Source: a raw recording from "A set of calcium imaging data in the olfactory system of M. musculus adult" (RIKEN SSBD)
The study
In vivo two-photon GCaMP imaging of sensory neurons, their axon terminals in glomeruli, and mitral/tufted cells in adult mice, comparing activity during nasal airflow (natural breathing, artificial sniffing or continuous flow) and during odors at several dilutions.

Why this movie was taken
It is one odor recording of that collection. A living, tracheotomized mouse expresses GCaMP3 (brighter when calcium rises) in olfactory bulb mitral/tufted cells (dendrites in glomeruli, inferred). Odor: enanthaldehyde, 1:100 (inferred from the file name); artificial sniffing, one cycle per 0.6 s (inferred). Both panels show the same 509 x 509 µm field. Left: fluorescence in gray. Right: dF/F against the mean of 48-53 s; black no change, red +30%, yellow +80%, white +150% or more, blue -25%, cyan -50%. 88 frames, 0.429 s apart, 3-frame running mean, from 39.9 to 77.3 s of an 81 s recording. Odor onset is not recorded; about 55 s is inferred from sampled trials of the series, and the offset is unknown. No motion or bleaching correction; the scan cannot resolve single sniffs, and fast flicker or banding may be aliasing.

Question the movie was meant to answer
Does mitral/tufted cell calcium change around the inferred odor time and, if so, where, in which direction and for how long?

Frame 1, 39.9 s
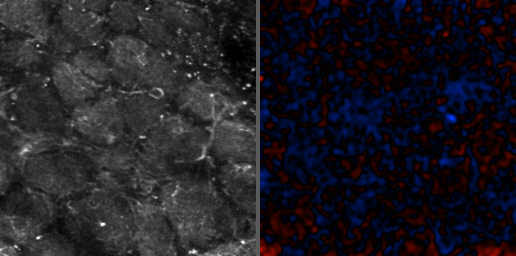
The mitral and tufted cells here are at rest or only weakly active, about 15 s before the inferred odor onset. GCaMP3 outlines a mosaic of rounded glomeruli, most roughly 80-130 µm across, where these output neurons spread their apical dendritic tufts. Brighter branching processes are probably thicker dendrites, and the ring at the end of one process may be a tufted cell body with a dim nucleus or a looped neurite. Dark seams between glomeruli probably hold unlabelled periglomerular cells, glia and vessels.

From other work, sensory neurons expressing one odorant receptor converge on one or a few glomeruli per bulb, where they release glutamate onto the tufts. Local interneurons inhibit both the terminals and the tufts, so an odor can raise calcium in some glomeruli and lower it in others. Airflow alone can also drive sensory neurons mechanically, so sniffing may set a rhythmic background on which enanthaldehyde, an aldehyde, acts.

For now no glomerulus stands out as strongly active: changes are small, mixed in sign and mostly finer than a glomerulus. A few central and right-hand glomeruli sit slightly below their 48-53 s level, which could be spontaneous or sniff-related fluctuation, slow drift or noise.

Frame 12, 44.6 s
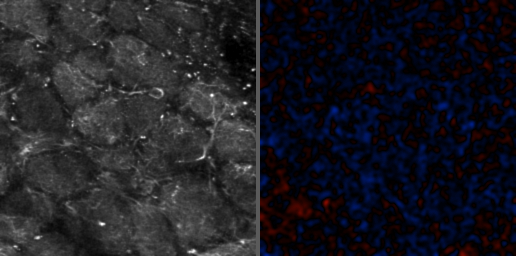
The mitral and tufted cells stay near rest, still about 10 s before the inferred odor onset, and no glomerulus gives a strong, lasting calcium rise. The best candidate for spontaneous or airflow-driven activity is one dim glomerulus beside the large oval one. Its tufts sit modestly above their 48-53 s level over much of its area from about 41.6 to 42.9 s, then fade to patches by 43.8-44.6 s. A glomerulus-wide change would fit shared sensory input to sister cells, but this one is weak and could also be slow drift.

The glomerulus holding the thick branching dendrite moves from slightly below that level to slightly above it around 43 s, then back down. This favours fluctuation over the steady drift I allowed for earlier. Brief bands of adjacent rises and falls near 40.8 and 42.9 s cross glomerular borders and probably reflect tissue movement during the scan, not calcium. Any odor response must stand out against this unsettled background.

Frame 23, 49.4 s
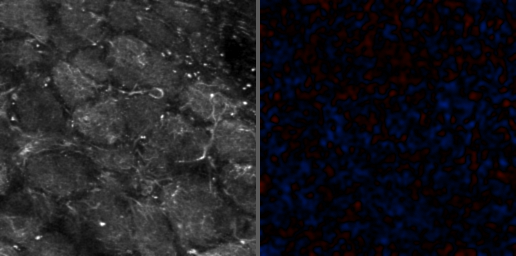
The mitral and tufted cells stay near rest, about 5-6 s before the inferred odor onset, and no glomerulus starts a lasting calcium rise. Weak positive patches around the dim glomerulus beside the large oval one persist to about 46.3 s and are gone by 47.6 s, so whatever drove them was transient. The glomerulus with the thick branching dendrite goes modestly up at 46.8 s, near baseline at 47.6 s, up again at 48.5 s, then slightly down in part by 49.4 s. Sniff-driven input to its tufts could do this, with aliasing slowing the rhythm, but small tissue movements could too.

The strongest change, at 46.8 s, is probably not calcium: paired rises and falls along neurites and glomerular borders form a band across many glomeruli, reappearing further down the scan at 47.6 and 48.5 s. That fits rhythmic pulse or breathing movement sampled by the scan. The quiet at 49.4 s is partly built in, because it belongs to the reference period.

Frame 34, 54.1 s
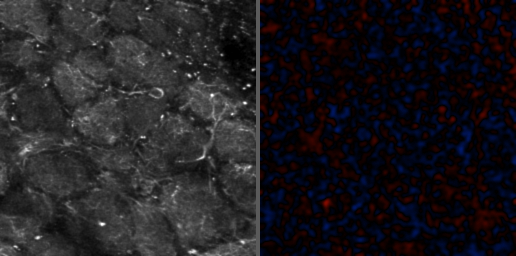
The mitral and tufted cells remain near rest up to about 1 s before the inferred odor onset, and no glomerulus shows a sustained rise or fall. The clearest transient is in the thick branching dendrite: its trunk rises at 50.2 s, then falls slightly below its mean by 51.1 s. A brief burst spreading along the dendrite could do this. However, a narrow fall borders the lower end of the trunk as it brightens, so a small sideways or focal shift is at least as likely.

Elsewhere, weak rises cross glomerular borders and change place between 50.2 and 51.9 s, which suits movement or shared airflow-driven fluctuation better than odor-selective input. At 54.1 s the remaining positive patches are weak. A fleck on a neurite between lower glomeruli is present at 53.2 and 54.1 s, but it is too small to be a glomerular response. This near-zero level is partly built in through 53 s; at 54.1 s, just outside the reference, the cells still sit close to it.

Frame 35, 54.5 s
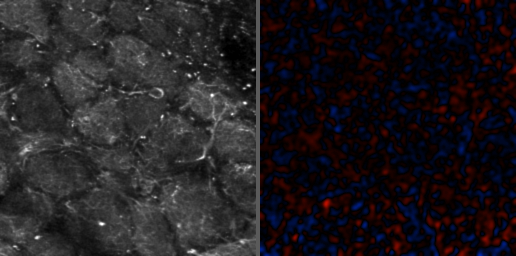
The mitral and tufted cells are still close to rest just before the inferred odor onset at about 55 s, and no glomerulus has begun a coherent rise or fall. The running mean shares most of its data with 54.1 s, so patterns that persist between these two frames are not independent confirmation.

The fleck on the neurite between lower glomeruli is slightly stronger. A local calcium rise in that process is possible, but a thin fall now runs just above it and another lies to its side, so a small shift of the bright neurite is at least as likely. Fine paired rises and falls also strengthen among the lower glomeruli, crossing their borders, which again suits tissue movement.

The weak branched rise below the dim glomerulus at the left persists, but it follows the dark seams between glomeruli rather than filling one tuft field. It therefore does not look like receptor-specific input.

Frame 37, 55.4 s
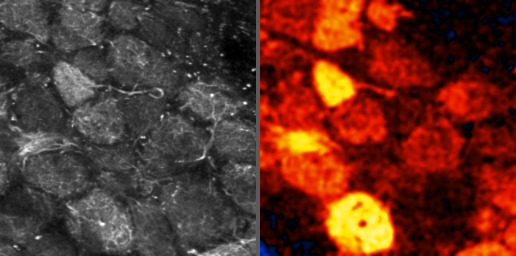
The mitral and tufted cells now respond strongly, most likely to enanthaldehyde, as the same response begins within one scan of this time in a second recording of the field with this odor. Within about 0.9 s, calcium rises across whole glomeruli without the paired falls that marked movement. Each receptor-specific input probably depolarises all the sister tufts in its glomerulus together, so the response follows glomerular borders.

The lower-left-centre glomerulus appears first, near +35% at 54.9 s, with weaker rises near the lower right edge. The lead is probably not biological: at 54.9 s even poorly driven tissue in the lower part of the field has risen a little while the rest is flat, as expected if odor arrived partway through a scan, and the running mean blurs onset further. By 55.4 s this glomerulus, the small glomerulus joined to the ringed process and the fibre-rich area above the large oval glomerulus reach about +75-90%.

The neurite leaving the small glomerulus also rises, but not clearly as far as its ring, suggesting calcium entry along a connected dendrite. Many others rise less, and a few barely change, so activation is broad but graded. One small patch at the field's corner, below the dim glomerulus, instead dips to about -10%, perhaps the first sign of suppression.

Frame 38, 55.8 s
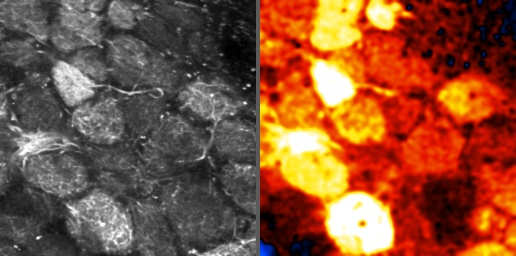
The mitral and tufted cells are still ramping up their response: calcium climbs further in most glomeruli, without the paired falls that marked movement. The three strongest sites (the lower-left-centre glomerulus, the small glomerulus with the ringed process, and the fibre-rich area) now reach about +150% or more, so the dF/F scale can no longer rank them. Weaker fields catch up: the large oval glomerulus and those near the upper edge reach roughly +90-130%, and the thick-dendrite glomerulus about +55%. This spread probably reflects graded receptor input shaped by local inhibition; the running mean stretches the rise.

One large dim lower-right glomerulus stays near baseline, so its input is weak or balanced by inhibition. The corner patch below the dim glomerulus goes the opposite way, to about -20%. Its tufts are probably part of a glomerulus cut by the field edge that loses ongoing input or is inhibited as the others rise; the same patch falls in a second recording of this odor. The glomerulus below the small one brightens most along its lower rim, perhaps because its tufts are unevenly driven or labelled.

The neurite reaches about +80% near its far end, yet the ring stays near baseline. If the ring is a cell body, little calcium signal has reached it; it may instead belong to another process.

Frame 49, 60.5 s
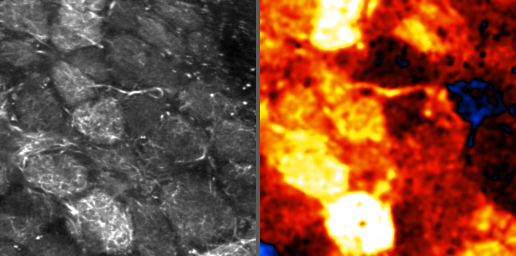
The mitral and tufted cells pass from a broad onset response into glomerulus-specific time courses. Most glomeruli peak near 56.2-57.1 s. The field above the ringed neurite then drops to near baseline by 57.5-58.0 s. The thick-dendrite glomerulus falls from about +80% to +15-25% at 58.8 s, crosses baseline near 60.1 s and is just below it by 60.5 s, about -4% in its core. GCaMP3 decay alone would stop at baseline, so this small undershoot, if it lasts, would mean that ongoing activity is being reduced. Local inhibition could do this, but so could weaker sensory release: in other mice, suppressed mitral/tufted calcium nearly always came with a fall in glomerular glutamate (PMC8059884).

The lower-left-centre glomerulus peaks near +200% and is still around +180%, while the small one falls from above +200% to about +65%, below its weaker, steadier neighbour. Simple odor clearance would not readily reorder them, so receptor adaptation, glutamate release or inhibition probably differs between glomeruli. An elongated field near the upper edge instead builds slowly, from about +40% at 57 s to +80% near 60 s, suggesting delayed or facilitating drive, or release from inhibition. The corner patch stays near -20%.

Calcium signal now follows the neurite to the ring's upper side, weakening my suggestion that the ring belongs to another process.

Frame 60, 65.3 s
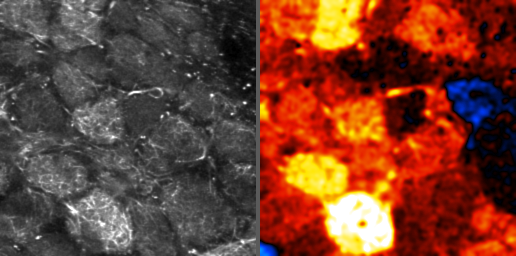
The mitral and tufted cells now mostly wind down from the odor peak, but at glomerulus-specific rates. The lower-left-centre glomerulus eases only from about +180% to +140%, so about 10 s after the inferred onset its drive probably continues but adapts. The strong upper-edge glomerulus and the large oval one relax slowly to roughly +85-90%, while the fibre-rich area falls faster, to about +20%. The elongated upper field fades from its delayed peak, and the glomerulus below and to the right of the ring edges up slightly. A common clearance of odor would not readily give such mixed directions; adaptation, differing glutamate release and local inhibition probably contribute.

Suppression in the thick-dendrite glomerulus reaches about -10 to -12% by 62 s and then stays level, strongest in spots and in the part of the trunk next to it. A steady plateau favours a maintained loss of activity over a brief rebound. The corner patch is also still suppressed, near -20 to -25%.

The small glomerulus drops further, to about +20%, and the neurite next to it returns to near +15% by 62.3 s, while the stretch toward the ring stays near +70%. This weakens my picture of one connected dendrite. In other work, a tufted cell's tuft, primary dendrite and soma follow one another closely (PMC8059884), so the far stretch may belong to another cell; slower calcium clearance or a focal shift could also separate them.

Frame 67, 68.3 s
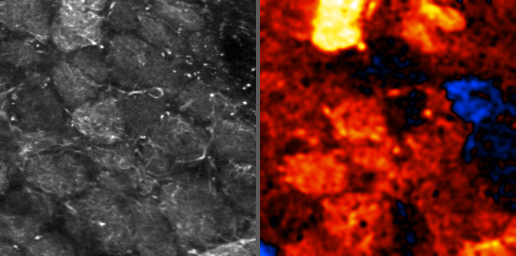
The mitral and tufted cells switch from a sustained response to a rapid redistribution of activity, probably because odor delivery ends near 67 s, about 12 s after the inferred onset. The lower-left-centre glomerulus eases to about +125% by 67.0 s, then falls through +50% at 67.8 s to +30% at 68.3 s. The large oval glomerulus falls in the same scans, from roughly +80% to just under +40%. Such a shared start suggests lost odor drive better than separate adaptation, and a second recording of this odor drops within one scan of the same time. GCaMP3 decay and the running mean probably stretch the fall.

The far stretch of neurite also loses about half its signal by 68.3 s, so lasting calcium there was not just slow clearance.

As these sites fall, others rise: the strong upper-edge glomerulus climbs from about +77% to +110%, one lobe of the elongated upper field from +47% to +63%, and the lower right edge from +30% to +47%. All three rises also occur at this step in the second recording, so they are a real response to the change. These cells may be released from inhibition, or their receptors may respond to the falling concentration. The thick-dendrite glomerulus stays near -13% and its lower neighbour sits a few percent below baseline, so suppression outlasts the main excitation there; the corner patch begins to recover, from about -25% to -17%.

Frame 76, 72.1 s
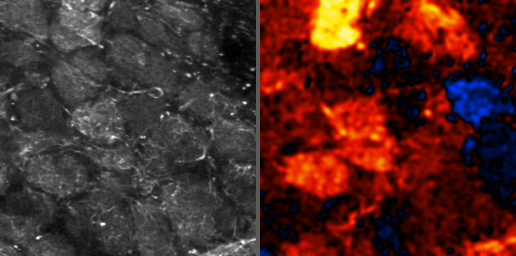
The mitral and tufted cells settle into an uneven after-state instead of returning together to rest. The lower-left-centre glomerulus falls on from about +25% at 68.7 s to +10% at 72.1 s, leaving one thin process brighter. That process may belong to a cell still active, but a small focal shift could also brighten it.

The large oval glomerulus stops falling and holds near +35% to 72.1 s, although its drop began together with that of the lower-left-centre one. The central glomerulus and the fields beside it also hold at about +30-40%. This is too long for GCaMP3 decay alone, and other glomeruli have come down to +10% or less, so residual odor or persistent firing is likelier than a drift of the whole field. The strong upper-edge glomerulus keeps most of its late rise, easing from about +103% to +86%.

The two suppressed sites part: the corner patch returns from about -16% to -5%, so its suppression lasted little longer than the odor response, while the thick-dendrite glomerulus stays near -13% 5 s past the inferred offset. Its lower neighbour stays just below baseline, without a clear trend.

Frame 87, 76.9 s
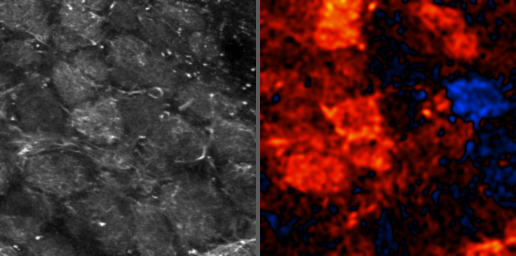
The mitral and tufted cells of the strong upper-edge glomerulus now lose about half of their remaining signal, 7-8 s after the lower-left-centre glomerulus dropped. Their calcium slips from about +87% to +75% by 74.3 s, then falls faster to roughly +40-45% by 76.9 s, with one side lagging at 75.2-76.0 s. A slow decline followed by a faster one is not simple GCaMP3 decay; firing probably outlasted the odor and is now weakening. Residual odorant or prolonged sensory release is the simpler explanation, because slice work found little recurrent excitation between tufted cells of one glomerulus (PMC8664379). Fibres shift in sharpness at 76.0-76.9 s, so a focal shift may add to the last step, but the fall began earlier.

Meanwhile two sites that had gone quiet become active again: from 76.0 s the small glomerulus rises from about +5% to +15% and the fibre-rich area from +6% to +21%. The same two rise at the same time in a second recording of this odor, which favours a calcium change, perhaps with a shift in airflow, over chance movement.

The large oval and central glomeruli barely decline, staying near +30%. The centre of the elongated upper field fades, leaving two lobes, perhaps two glomeruli. Suppression near -13% in the thick-dendrite glomerulus still persists about 10 s past the inferred offset, so neither excitation nor inhibition has fully reset.

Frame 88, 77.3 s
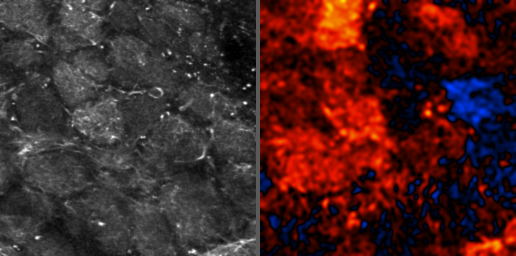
The mitral and tufted cells have still not returned to rest at the end of the movie, about 10 s after the inferred offset. The strong upper-edge glomerulus stays near +45-50% instead of falling further, so its activity has dropped only partway.

The large oval and central glomeruli remain near +25-30%. The late rise continues in the fibre-rich area between and beside them, now about +24%, and in the small glomerulus, about +17%. Because it grows over several scans, keeps to these two sites and recurs at the same time in a second recording of this odor, renewed activity explains it better than tissue movement; what drives it is unknown. Movement does blur this last frame: fine paired rises and falls cross glomerular borders in the lower field, and could also account for the fading lower lobe of the elongated upper field.

Suppression near -13% persists in the thick-dendrite glomerulus, though its outline is more ragged. The same glomerulus also stays below baseline, more weakly, in the second recording, which argues against chance drift. A lasting loss of sensory release or lasting inhibition could cause it; a focal shift of its dendrite after the odor cannot be excluded.

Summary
Mitral and tufted cells spread dendritic tufts in glomeruli, each receiving sensory axons that, from other work, share one odorant receptor; local interneurons shape the output. From 39.9 to 54.5 s these cells stayed near rest, with weak fluctuations partly due to movement. Calcium rose across whole glomeruli at 54.9-55.4 s, and most peaked near 56.2-57.1 s, while a small patch at the field's corner fell to about -20%.

Time courses then diverged. The lower-left-centre glomerulus eased from about +200% to +125% by 67.0 s, then fell to about +30% by 68.3 s and +10% by 72.1 s. An elongated upper field built up slowly to a peak near 60 s. The thick-dendrite glomerulus rose to about +80%, crossed baseline near 60.1 s, and stayed near -10 to -13% from 62 s to the end. The strong upper-edge glomerulus rose again, from +77% to +110%, as the lower-left-centre one dropped, and kept about +45-50% at 77.3 s. From 76.0 s the small glomerulus and the fibre-rich area rose again weakly. Graded and differently timed receptor input, adaptation and local inhibition probably together set these different responses.

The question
The movie answers this partly: clearly for timing, place and direction, less so for cause and duration. Calcium is near baseline at 54.1 s, and by 55.8 s it has risen across most glomeruli, to very different heights; one large lower-right glomerulus responds only weakly. Suppression takes two forms: the corner patch falls at onset and recovers by about 72 s, and the thick-dendrite glomerulus switches from excitation to a weaker suppression still visible at 77.3 s. Excitation lasts from a few seconds to more than 20 s. A second recording of the same field and odor shows the same pattern, with onset and drop within one scan, so the response is repeatable. Onset and offset times are still inferred from the signal, and without an airflow-only control enanthaldehyde cannot be proved the cause. Movement and focal shift blur small residual signals, and the recording ends before full recovery.

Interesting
1. The thick-dendrite glomerulus goes from excitation to suppression lasting about 17 s. Delayed inhibition may silence sniff-driven firing, or sensory release itself may fall, as it nearly always did in suppressed glomeruli in other work (PMC8059884). I am moderately confident that it is real, because it follows the glomerular border and recurs, more weakly, in the second recording, but its dendrite also looks less distinct late on, so a focal shift could add to it. Imaging glutamate and calcium together, with airflow-only trials and local GABA receptor block, would test this.

2. The strong upper-edge glomerulus rises at the moment the lower-left-centre one drops, and then outlasts it. Release from inhibition, receptors that respond to the falling concentration, or lingering odorant could explain it. The event is clear and repeats in the second recording; its cause is uncertain. Imaging its sensory terminals while measuring odor concentration would show whether input also rises.

3. The neurite from the small glomerulus carries signal partway by 55.8 s and to the ring's upper side by 60.5 s, and its near part later fades before its far part. This may reflect compartmentalised dendritic calcium or two overlapping cells; my confidence is low. Sparse labelling, a depth stack and fast line scans along the process would separate these.

